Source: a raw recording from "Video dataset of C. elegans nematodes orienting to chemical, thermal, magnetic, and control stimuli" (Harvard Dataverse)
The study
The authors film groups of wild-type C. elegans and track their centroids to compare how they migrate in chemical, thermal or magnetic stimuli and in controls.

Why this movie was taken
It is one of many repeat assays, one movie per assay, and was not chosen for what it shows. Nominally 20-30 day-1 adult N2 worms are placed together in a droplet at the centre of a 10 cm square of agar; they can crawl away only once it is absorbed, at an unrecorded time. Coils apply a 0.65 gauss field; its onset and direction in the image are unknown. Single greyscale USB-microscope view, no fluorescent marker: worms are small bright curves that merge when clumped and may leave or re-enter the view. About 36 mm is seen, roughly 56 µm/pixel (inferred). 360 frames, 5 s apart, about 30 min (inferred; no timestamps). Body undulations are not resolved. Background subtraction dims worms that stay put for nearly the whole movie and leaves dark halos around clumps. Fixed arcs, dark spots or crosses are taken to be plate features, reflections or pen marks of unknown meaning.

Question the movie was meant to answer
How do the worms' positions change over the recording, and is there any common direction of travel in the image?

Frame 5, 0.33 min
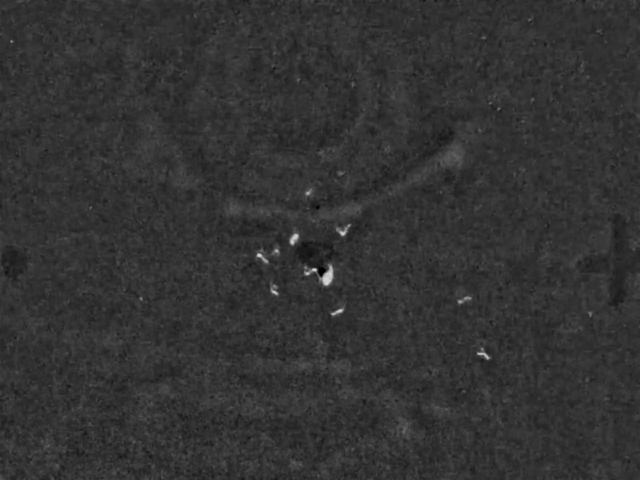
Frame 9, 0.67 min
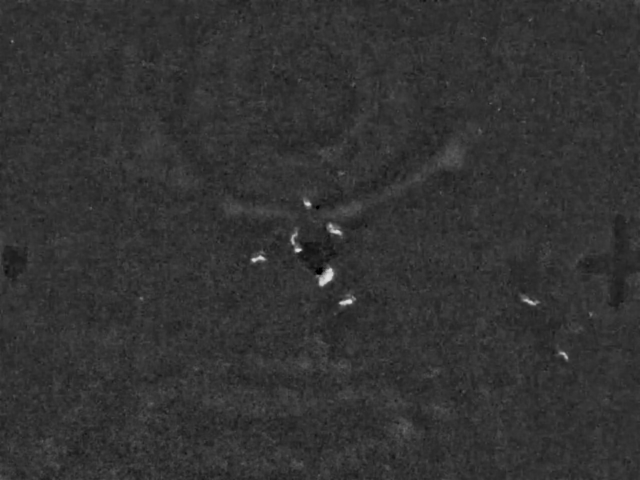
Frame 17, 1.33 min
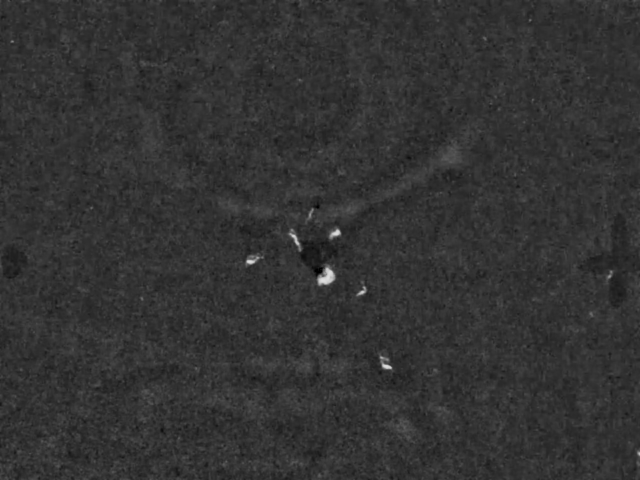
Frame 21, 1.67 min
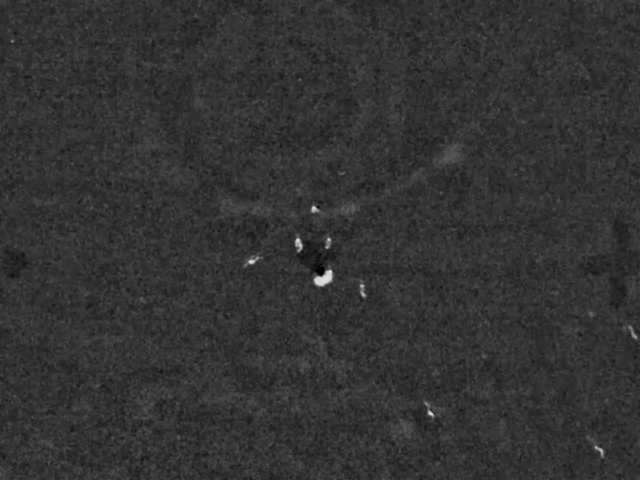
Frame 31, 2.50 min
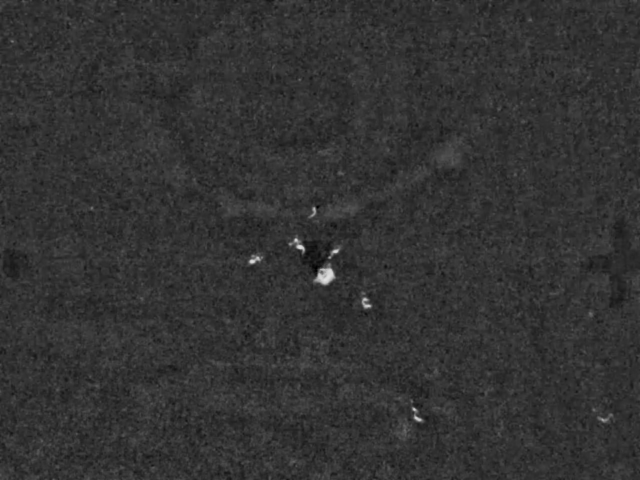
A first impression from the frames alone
Worms crawl into a central clump that then persists to the end. Seen: nearly all the loose neighbours present at the start crawl in separately by about 4.9 min. The mass keeps bending and repacking but is still there at 29.92 min, although at least two members leave for runs of several mm. Knowledge: N2 aggregates little on food, and worms removed from food normally shift from local search to dispersal. Inference: free exit combined with frequent return suggests a local cue, contact-induced turning or a weakly wet patch rather than firm trapping. The cause is not resolved.

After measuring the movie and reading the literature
Worms linger together where the droplet was
A small knot of worms, already present when filming begins, takes in at least six of about ten neighbours within five minutes and is still at the presumed droplet site after half an hour; all five other movies opened also keep a central knot for most of the recording, with or without a magnetic field, but why the worms stay was not tested.

Two tests this finding needs are missing: dwell time in the clump was not compared with a random model, and no lone-worm or pre-wetted-spot control exists here. Why the worms stay is therefore untested.

What is seen: worms in this assay are delivered in a drop. At frame 1 several are already far away, and a small tangle lies beside a dark disc with about ten loose worms within some 5 mm. At least six of about ten enter it one at a time by 4.9 min. The first reader overstated two points: the tangle exists from the start, and not nearly all neighbours join. One worm stays apart to the end, the lower-right position stays separate until about frame 177, and one worm leaves at frame 15. Bright core area goes from 319 to 430 to 363 px while the ring falls from 460 to 122 px. Worms leave for 13-15 mm at frames 152 and 194; one returns near 230.

All five other movies keep a central clump for most of the recording, two loosening by the end; both cancelled-field controls have one. Early ring emptying is clear in only one of the five, LINMTX_1, and weak in LINMTX_4.

Attraction is neither shown nor excluded. For it: steering here exceeds all 30 sham centres within 4 mm (67 steps), and a walk with pauses predicts too few arrivals (2.2-3.5 of ten, P 0.005-0.07). Against it: the other five movies give +0.04, matched by 28% of shams; inward step bias is not significant; reversals are not more frequent when heading away; a walk without pauses predicts 3.2-4.5 arrivals, P 0.06-0.24. Slowing near the clump is strong here but slight elsewhere, which weakens my preferred account too.

That account, about even odds, is local search by slow worms beside an existing tangle plus holding by contact or film. The nearest paper opened, PMC6522220, reports transient N2 aggregation on food and acknowledges film adhesion. Moisture-seeking is unlikely, since N2 avoids wetter agar (PMC4759535). Secretions remain possible (PMC3254649).

Could processing have made this? Background subtraction dims still worms and makes dark halos, compressed highlights and overlap spoil counts, and 5 s sampling blurs identities. None creates a reshaping mass with individual worms seen entering it, but they do limit the numbers. The source preprint was not found. The result is mostly a feature of droplet assays, and a caution that worms tracked away from the centre are only those that left.

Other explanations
1. Short-range attraction to other worms or their secretions (about 25%). For: steering here above all shams (n=67-97 steps), weakly positive when pooled (+0.09, 5% of shams; +0.08 at 3.9-6.2 mm, 7%); arrivals above the pausing walk; N2 hermaphrodites attracted to picomolar indole ascarosides with or without food (PMC3254649). Against: five others +0.04 at 1.5-3.9 mm, 28% of shams; no significant inward step bias; reversals not more frequent when heading away; few tracks, uncorrected bins; the arrivals themselves prompted the test.
2. Active attraction to moisture (about 5%). Against: N2 avoids wetter agar and pure-water drops, though rarely responds to isotonic buffer (PMC4759535). Passive capillary holding is not excluded.
3. Droplet not yet absorbed, worms confined (about 15%). For: some movies packed early with worms emerging after about 15 min (LINMTX_10, NOFIELD_7). Against here: worms already free at frame 1 and crossing in and out.
4. Magnetic-field effect (about 2%). Against: both cancelled-field movies keep clumps with more bright area than this movie. N=2 controls.
5. Imaging artefact (about 3%). Against: continuous reshaping and individual entries.

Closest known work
NEAREST, OPENED: PMC6522220 (passages). Clusters in npr-1 and N2 on food; 40 N2 disperse after initial transient aggregation; rules are cluster-edge reversal, density-dependent slowing and taxis to neighbours; film adhesion discussed. Same: worms kept in a cluster by contact-level behaviour. Differs: on food, mainly npr-1, no droplet start. Left as new: only that N2 released from a droplet, nominally without food, keep a central clump for most of 30 min in 6 of 6 movies, a description without a mechanism.
PMC3254649 (opened, passages): N2 hermaphrodites attracted to added indole ascarosides; mentions N2 aggregation under limited food.
PMC4759535 (opened, passages): N2 avoids wetter agar and hypo-osmotic drops, rarely responds to PBS.
PMC3818405 (opened, passages): single N2 off food, a sizeable fraction directed over tens of minutes; single animals used to exclude interactions, after 10 min free crawling.
PMC4525075 (opened, passages): droplet release by wicking; no clump result seen.
Not opened: PMC4445038, PMC8354456, PMC12757804 (starved L1s or days of starvation); PMC12310198, PMC4358340 (local then global search).

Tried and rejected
Clump area as a head count: overlap makes at least six joiners add only about 110 px. Mean inward step: negative in the other movies (-0.09 to -0.21) because tracks start at the core, and -0.08 even in an unbiased simulation, so weak alone. Pooled steering without shams (+0.10): marginal against shams (5-15% as large). Automatic track ends as joins: tracks break at contacts, so arrivals were counted by eye. Arrival simulation: hand-listed starts including merged pairs; depends on contact radius, pauses, and the stationary top worm. Not run: dwell time against a random model.

